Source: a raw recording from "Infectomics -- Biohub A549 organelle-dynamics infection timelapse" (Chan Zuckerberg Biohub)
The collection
Live A549 human lung adenocarcinoma cells carrying fluorescent reporters are filmed on Mantis, a combined label-free and light-sheet microscope, to follow organelle dynamics with and without virus. With this marker, 9 fields are uninfected (well A1) and 45 are infected with dengue virus at MOI 5 (wells A2, A3, B1, B2, B3). Fields were not chosen for what they show, and fields of one well can overlap.

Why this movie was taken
It is one uninfected control field, well A1, with no virus or vehicle added. Left panel: fluorescence, green = G3BP1 (cytosolic; gathers in stress granules), magenta = pAL40, a viral infection reporter. The record does not give its design; flavivirus sensors of this kind are generally ER-anchored and enter the nucleus once cut by the viral protease. Right panel: label-free phase of the same field, one plane. 0.227 µm per pixel; 67 frames, 30 min apart, from 5 h to 38 h after the other wells were infected. Fluorescence is a projection that may miss part of the cell depth, at fixed contrast with gamma 0.7; the brightest parts can saturate. Bleaching, drift and focus are uncorrected.

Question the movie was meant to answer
Without virus, how do the G3BP1 and reporter signals and the cells themselves look and behave over these 33 h, as a baseline for the infected wells?

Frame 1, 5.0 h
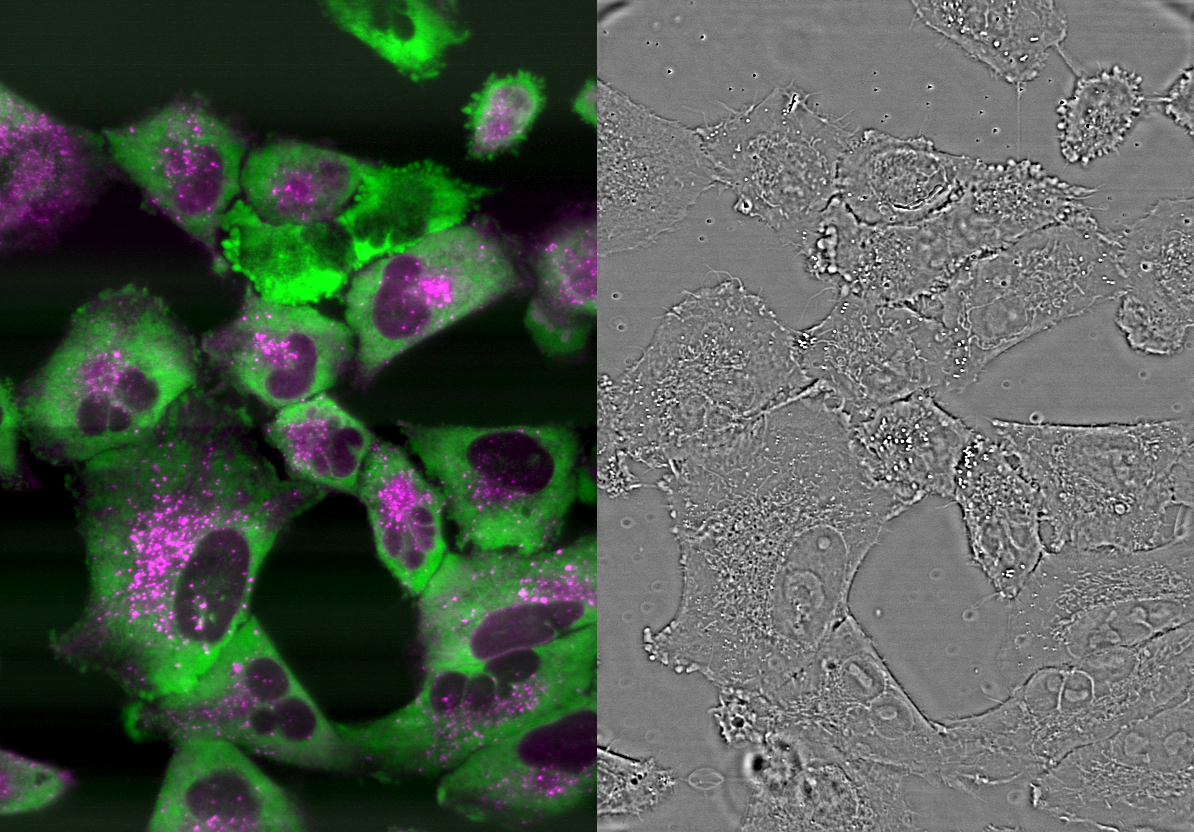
These uninfected A549 lung epithelial cells are in a resting translational state, with G3BP1 still dispersed in the cytosol. G3BP1 is an RNA-binding protein: in other work, when stress blocks translation initiation and polysomes release their mRNA, it promotes condensation of that RNA into stress granules (PMC10824102). Here it fills the cytoplasm smoothly, leaves the nuclei dark, and forms no clear granules. The saturated patches along the blebbed edges of two or three strongly expressing cells look like thick cytoplasm rather than condensates.

The pAL40 reporter should report viral protease activity, probably by moving into the nucleus once cut. Its nuclei are not empty even without virus: in most, the diffuse signal about matches the cytoplasm around them (ratio near 1, against about 0.2 for G3BP1), so a little reporter is probably nuclear already, but almost none is strongly enriched there. The brightest signal sits in puncta crowded beside the nucleus, not in the reticular pattern of an ER anchor. I would guess these are lysosomes or Golgi-area vesicles holding reporter under turnover, though aggregates are possible. The brightest G3BP1 cells show almost none, so expression is uneven.

The cells are spread and subconfluent, with gaps to migrate into. Several have lobed or multiple nuclei, suggesting earlier faulty divisions. The baseline must show how much granule formation, reporter redistribution, division and death occur without dengue.

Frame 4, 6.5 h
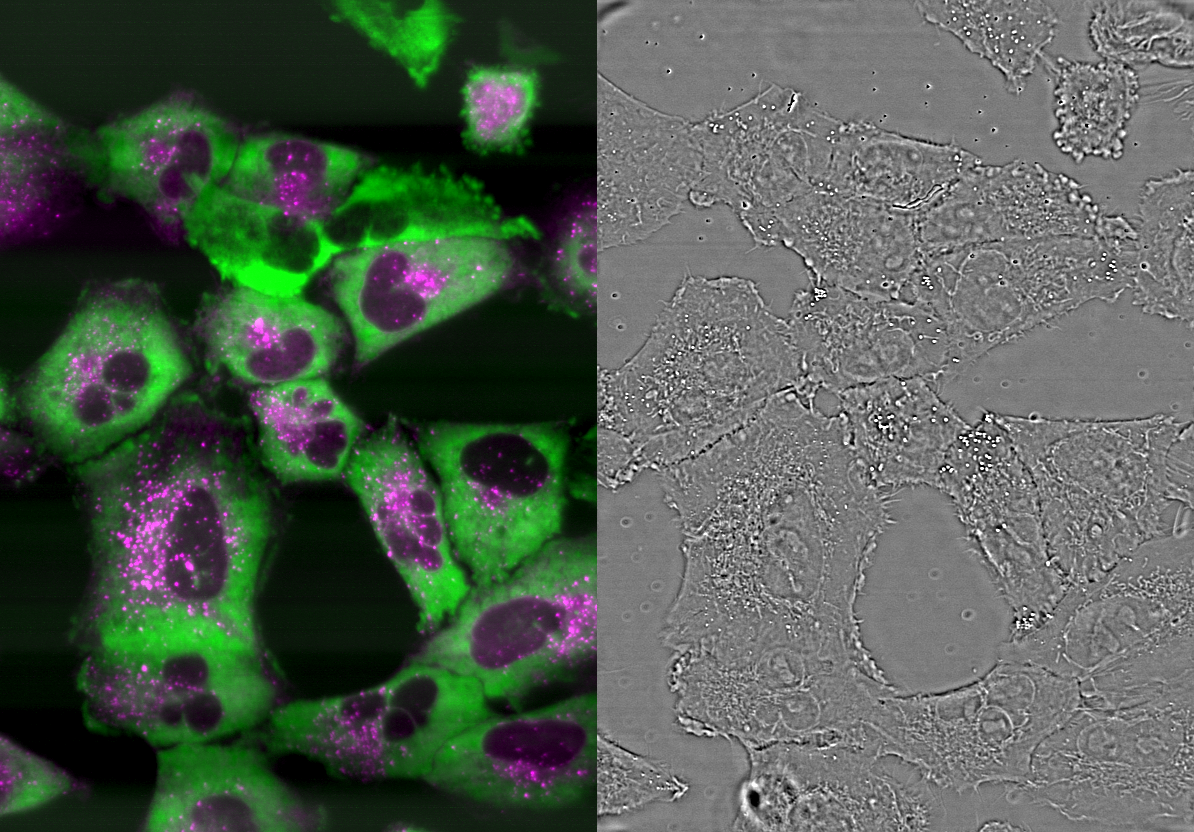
The cells are migrating and remodelling their edges with no sign of a stress response. Beside the central gap, the elongated cell with the lobed nucleus pushes its front further along the free space, while the largest cell pulls in its pointed corner and settles into a straighter margin. Below it, the three-lobed cell withdraws its long tail and broadens away from the gap as a neighbour advances toward the vacated ground. This probably reflects actin-driven protrusion coupled to actomyosin retraction and adhesion release.

One of the strongest G3BP1 expressers loses most of its blebs and spreads, so its nuclear lobes now stand out. Its saturated rim thins as it flattens, which supports thick cytoplasm rather than condensates, although a bright patch remains at its lower edge. G3BP1 stays diffuse elsewhere, so this much movement does not trigger visible granules.

pAL40 puncta still cluster beside nuclei, one cluster nestling in a nuclear indentation, as expected near a centrosome or Golgi. Nuclei gain no clear reporter signal.

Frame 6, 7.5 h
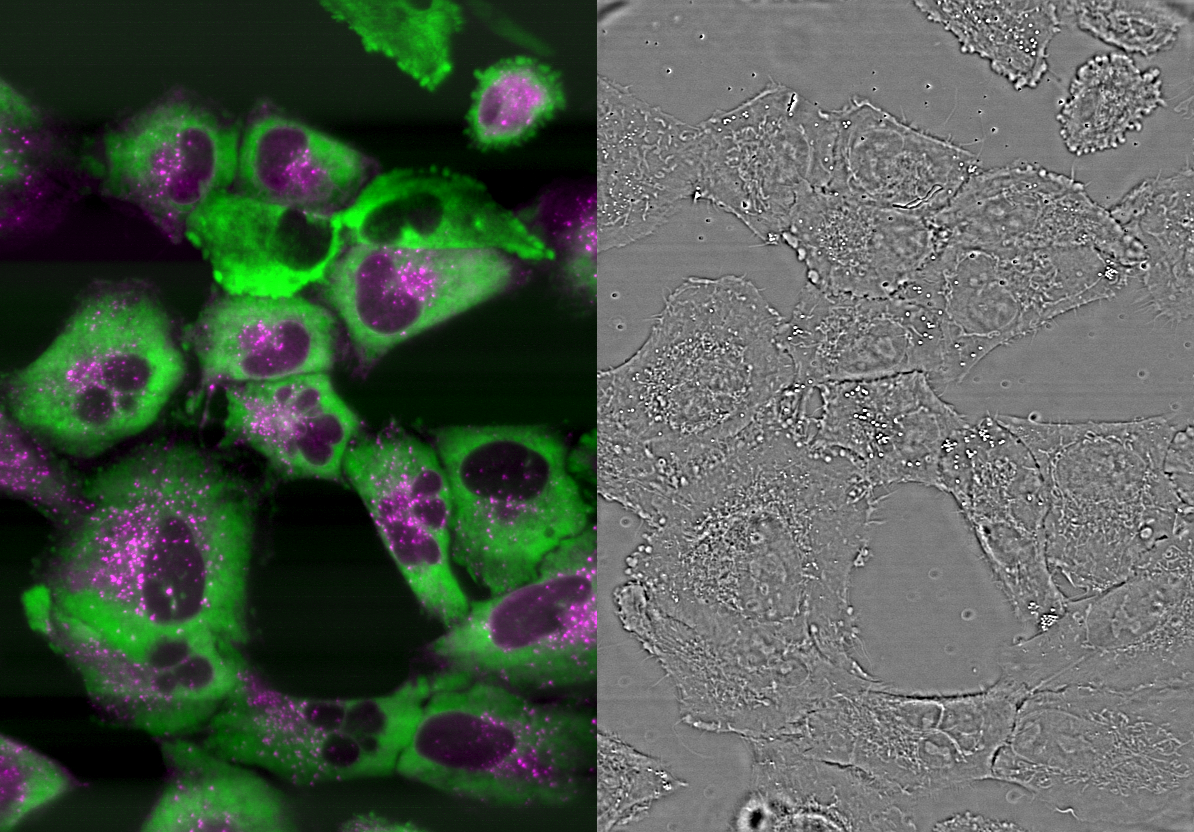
The largest cell beside the central gap is now crawling away from it. It first throws out a narrow, curled ruffle on its far flank, which then broadens into a G3BP1-filled lobe over or alongside its three-lobed neighbour. Its gap-side margin withdraws and its nucleus shifts and tilts the same way, as expected if actin-driven protrusion is coupled to rear contraction. The gap widens slightly, so free space alone is not setting its direction.

Inside this nucleus's outline, the same small streaks of G3BP1 and pAL40 persist and travel with it. I would guess they mark cytoplasm in a nuclear groove, which fits their position better than unrelated vesicles lying above. They should not be scored as nuclear reporter activation.

In the multilobed cell above the gap, the nuclear lobes spread around the pAL40 cluster, probably reflecting cytoskeletal forces near the centrosome. G3BP1 remains diffuse, with thick bright edges but no clear granules, and no cell visibly divides or dies.

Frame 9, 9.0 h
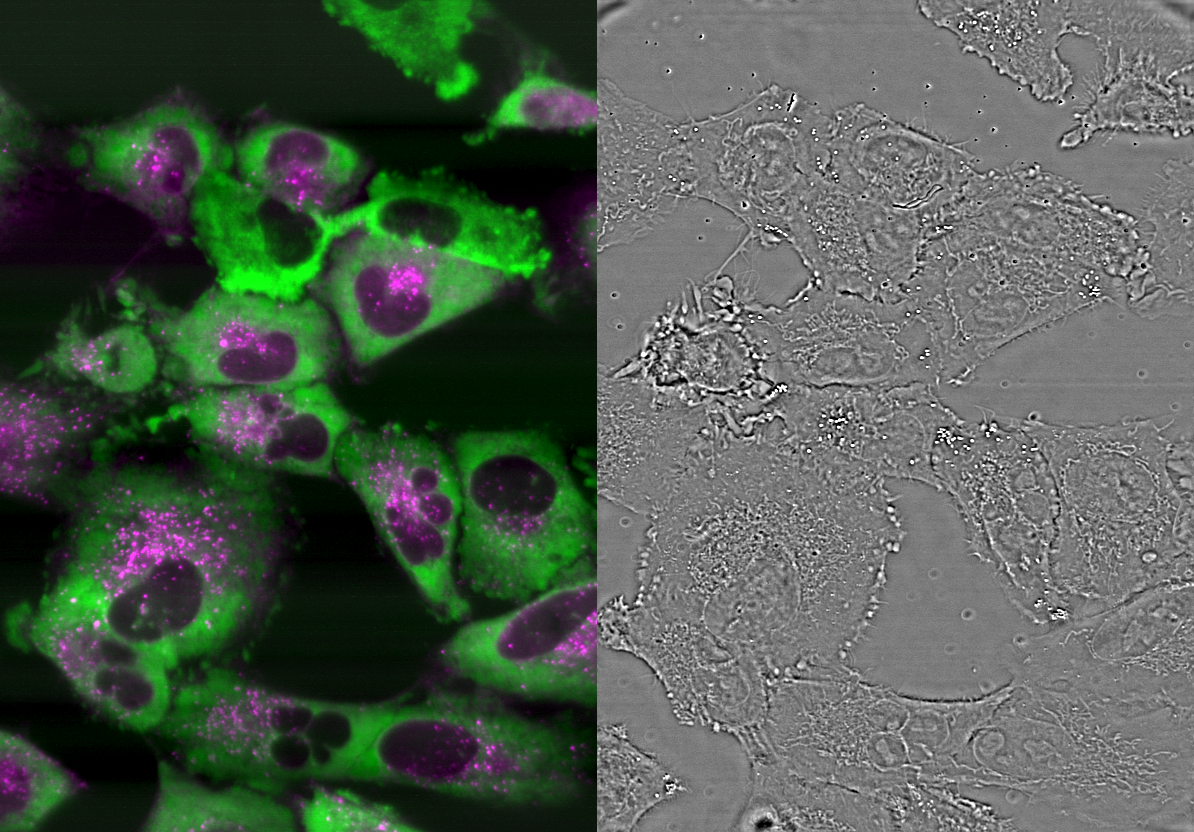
The three-lobed cell left of the cluster has probably entered mitosis. It stays spread until 8.0 h, then by 8.5 h is a sphere anchored by retraction fibres. Its separate nuclear voids are gone, and G3BP1 fills the cell around a smaller, curved dark zone, as expected after envelope breakdown with condensed chromosomes excluding cytosol. pAL40 puncta scatter around it. By 9.0 h the cell is smaller and heavily blebbed, with no visible daughters; troubled mitosis or death both remain possible. Neither rounding nor blebbing produces clear G3BP1 granules.

The largest cell reverses course, so its move away from the gap was brief. It throws a ruffled fan into the gap at 8.0 h, then spreads a broad lamella there while its nucleus turns, carrying its internal streaks along.

At the upper edge, a compact cell flattens into a wedge and its nucleus becomes distinct at 8.5 h, carrying about half the diffuse pAL40 of its reporter-rich cytoplasm. A strong expresser can therefore have a visibly labelled nucleus without virus, but the signal is not concentrated there as protease activation should make it.

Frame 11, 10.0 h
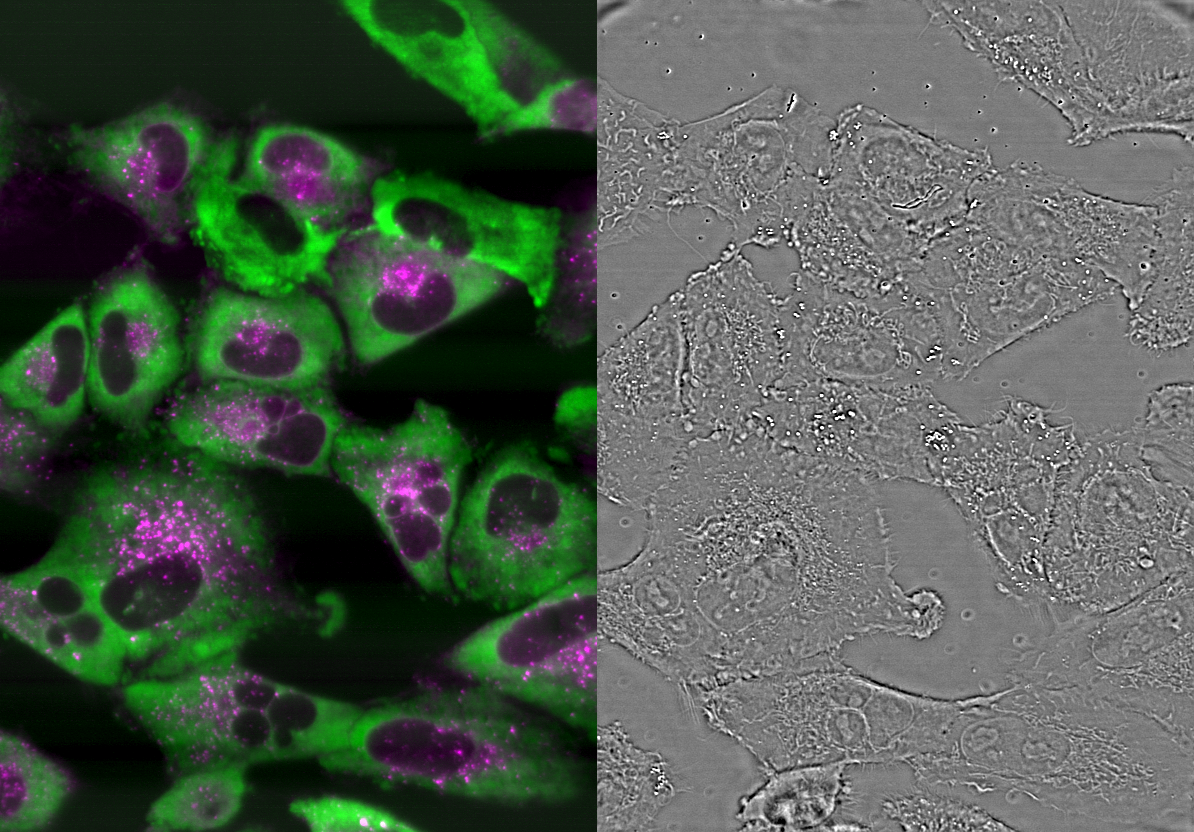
The rounded cell left of the cluster has completed mitosis, which settles the doubt in my last note: the blebbing belonged to division, not death. By 9.5 h two daughters lie flattened against a straight shared border, and G3BP1 again outlines a nucleus in each, so envelopes have reformed and exclude it. The three-lobed mother's separate lobes have been replaced by one elongated nucleus per daughter, each lying along the shared border. At 10.0 h the right-hand one is already pinched toward one end, so lobing returns early; equal chromosome sharing cannot be judged. pAL40 puncta gather on the far side of each nucleus from the division plane, as expected if they follow the centrosomes and Golgi to the spindle poles. No granules or nuclear reporter signal follow.

At the lower edge another cell contracts into a compact, refractile body with a small, blurred dark zone; it may be rounding for mitosis.

The largest cell sends a narrow process into the gap, tipped by a curled ruffle, as its lobed neighbour spreads outward. The strong expresser at the upper edge smooths and elongates, exposing its nucleus, with G3BP1 still diffuse.

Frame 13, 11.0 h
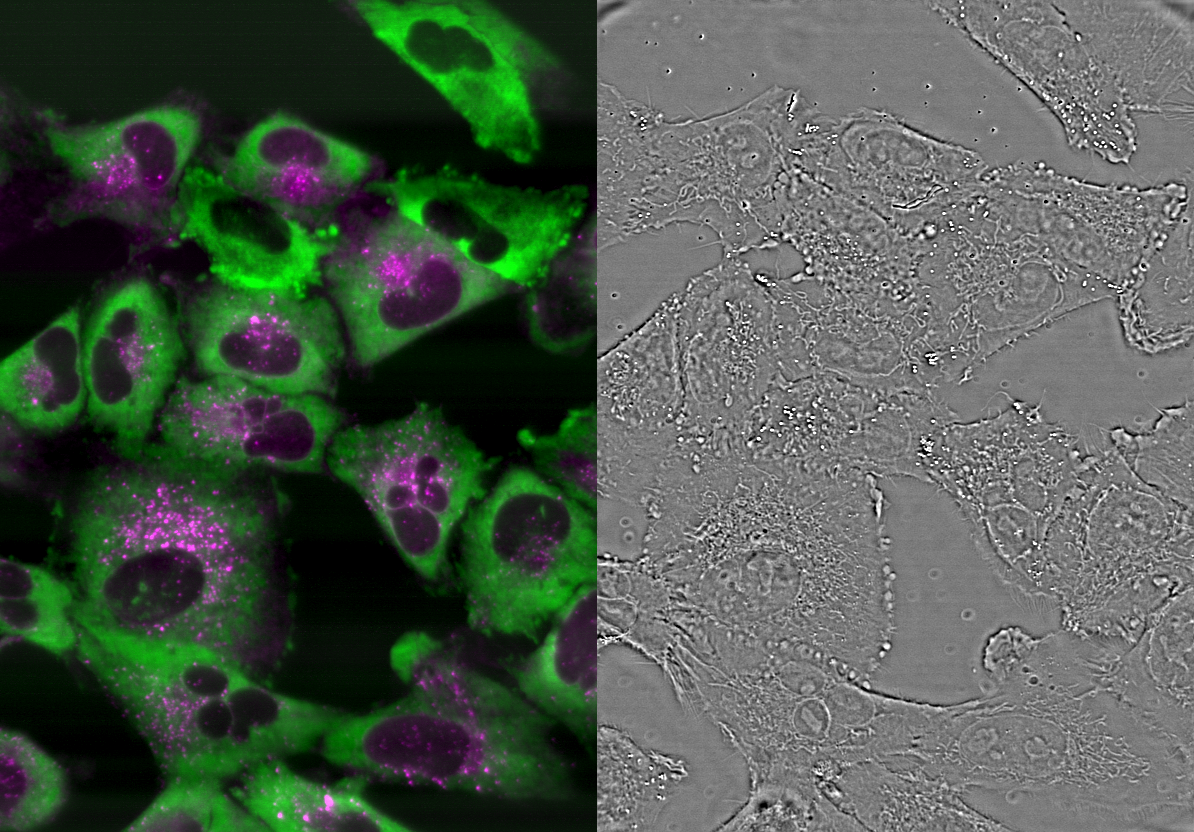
The two daughters of the earlier division keep reshaping their nuclei. By 10.5 h the left nucleus is pinched into two lobes and the other also has a separate-looking lobe. Lobing thus returns within about an hour of envelope reformation, perhaps because chromosomes were enclosed unevenly or because the cytoskeleton indents soft envelopes.

The largest cell abandons its process into the gap: the curled ruffle is drawn back to its corner by 10.5 h, and by 11.0 h the margin is straight and beaded with small blebs, as expected from rear-like contraction. The cell below then raises its own ruffled lobe into the gap, while the lobed neighbour on the far side pulls away.

Both strong expressers beneath the upper gap bleb again. G3BP1 fills these round peripheral knobs, which should not be counted as stress granules. No nucleus clearly gains pAL40.

The compact cell at the lower edge broadens but leaves the field partly, so mitosis there remains unproven.

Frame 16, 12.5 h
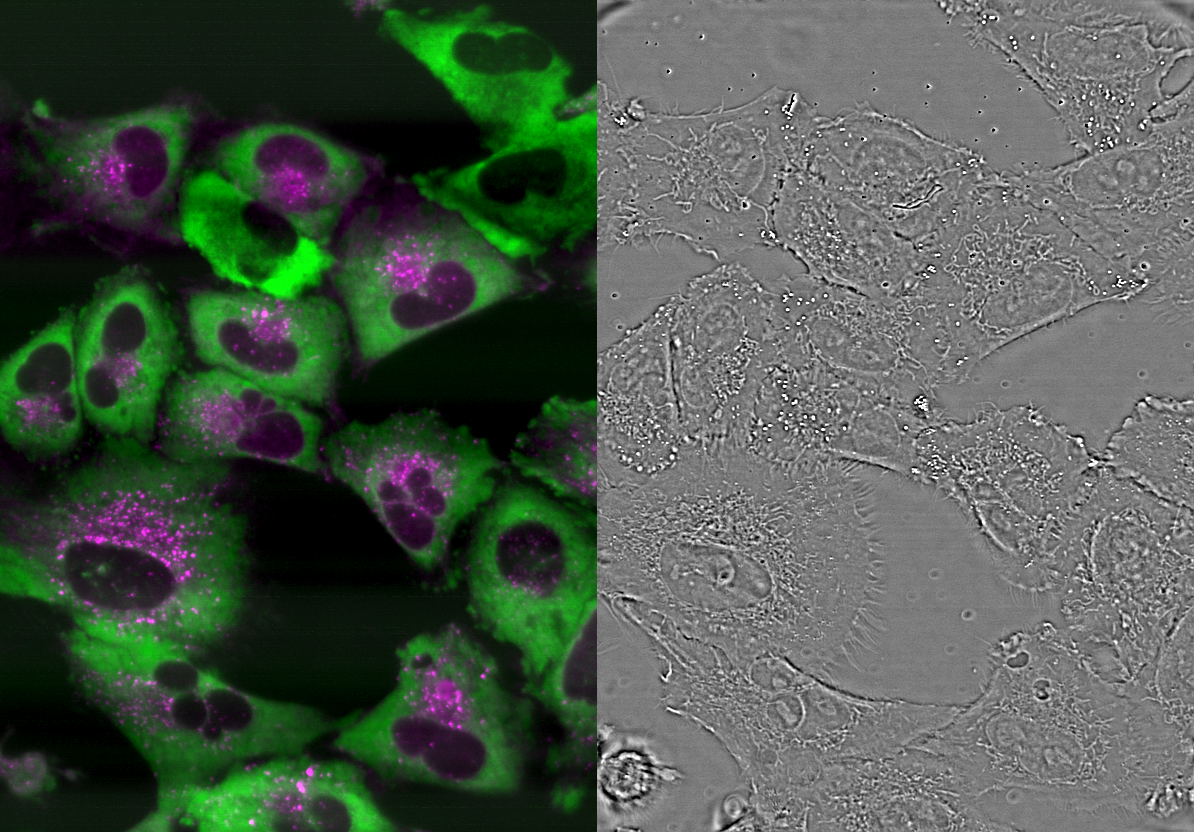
The largest cell is now moving away from the central gap, its beaded margin having been the start of a true rear. By 12.0 h blebs give way to retraction fibres, and by 12.5 h a fringe marks where adhesions let go slowly. Its nucleus and pAL40 puncta shift the same way.

Across the gap, the lower cell keeps ruffling. Round, G3BP1-free vacuoles appear just behind its front at 12.5 h, probably macropinosomes closing from ruffles. Its pAL40 puncta condense into one cluster beside a nucleus that is becoming indented.

At the lower edge, a spread cell rounds into a smooth sphere on radiating fibres at 12.0 h, then becomes a smaller, rough and blebbed body with little G3BP1 by 12.5 h. The fibre-anchored sphere suits mitotic rounding followed by division; the dim fluorescence may only mean that the cell has risen partly out of the imaged depth, so death cannot be inferred.

Both strong expressers lose most blebs again. One keeps a saturated patch at one end, probably thick cytoplasm, and G3BP1 forms no clear granules.

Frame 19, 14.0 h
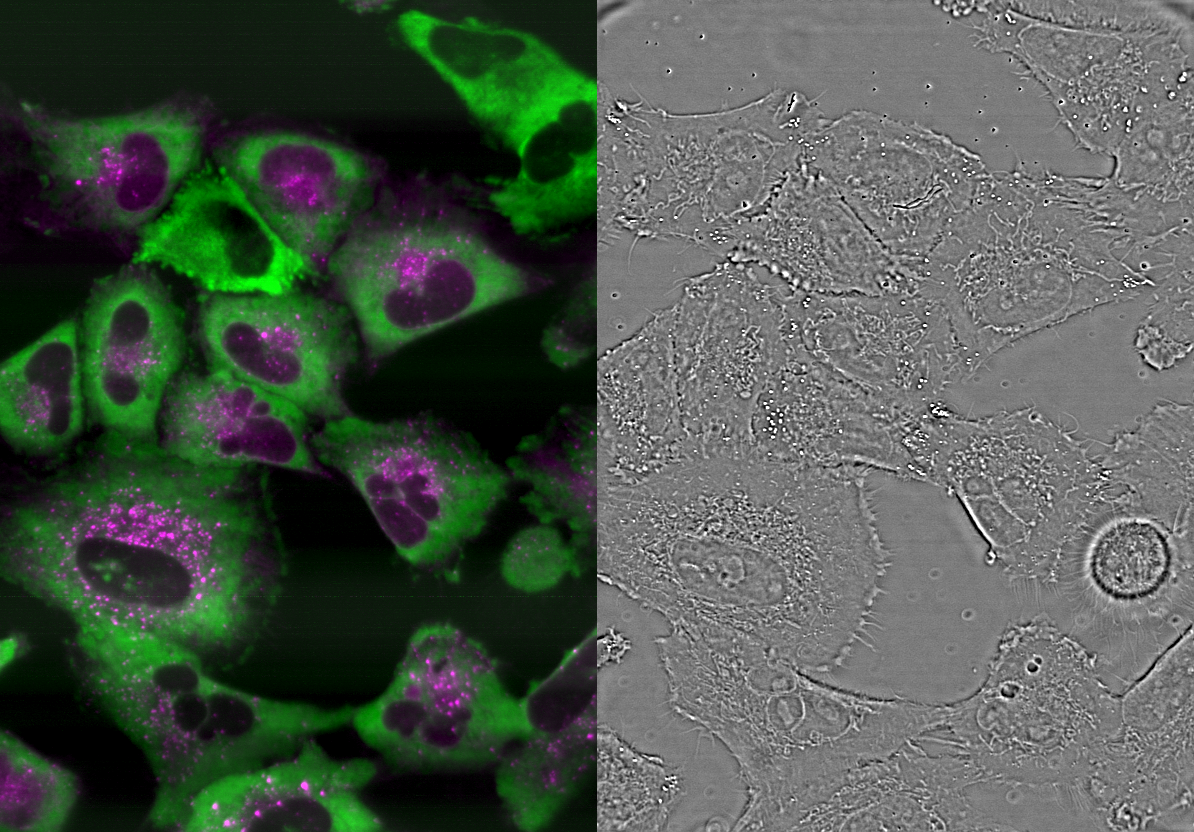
The round-nucleus cell at the right of the central gap has probably entered mitosis. At 13.0 h its nucleus is smaller, with pAL40 dots over it. By 13.5 h the cell is a sphere on retraction fibres, with G3BP1 filling the former nuclear void, as expected after envelope breakdown. At 14.0 h it is smaller, dimmer and strongly refractile, perhaps because it has risen partly out of the imaged depth. No daughters are visible yet.

The lower-edge cell that rounded regains G3BP1 at 13.0 h and respreads, so it did not die. It may have divided, with the body at the left edge as a possible sister. Its centre is rich in pAL40, which makes it hard to tell whether the reporter lies in or over the nucleus.

The largest cell stops retreating: a thin G3BP1-containing margin moves back over its fibres and its nucleus shifts toward the gap. The vacuolated cell contracts and its nucleus becomes more deeply lobed around the pAL40 cluster. The central strong expresser flattens and its saturated patch shrinks, again favouring thick cytoplasm over granules.

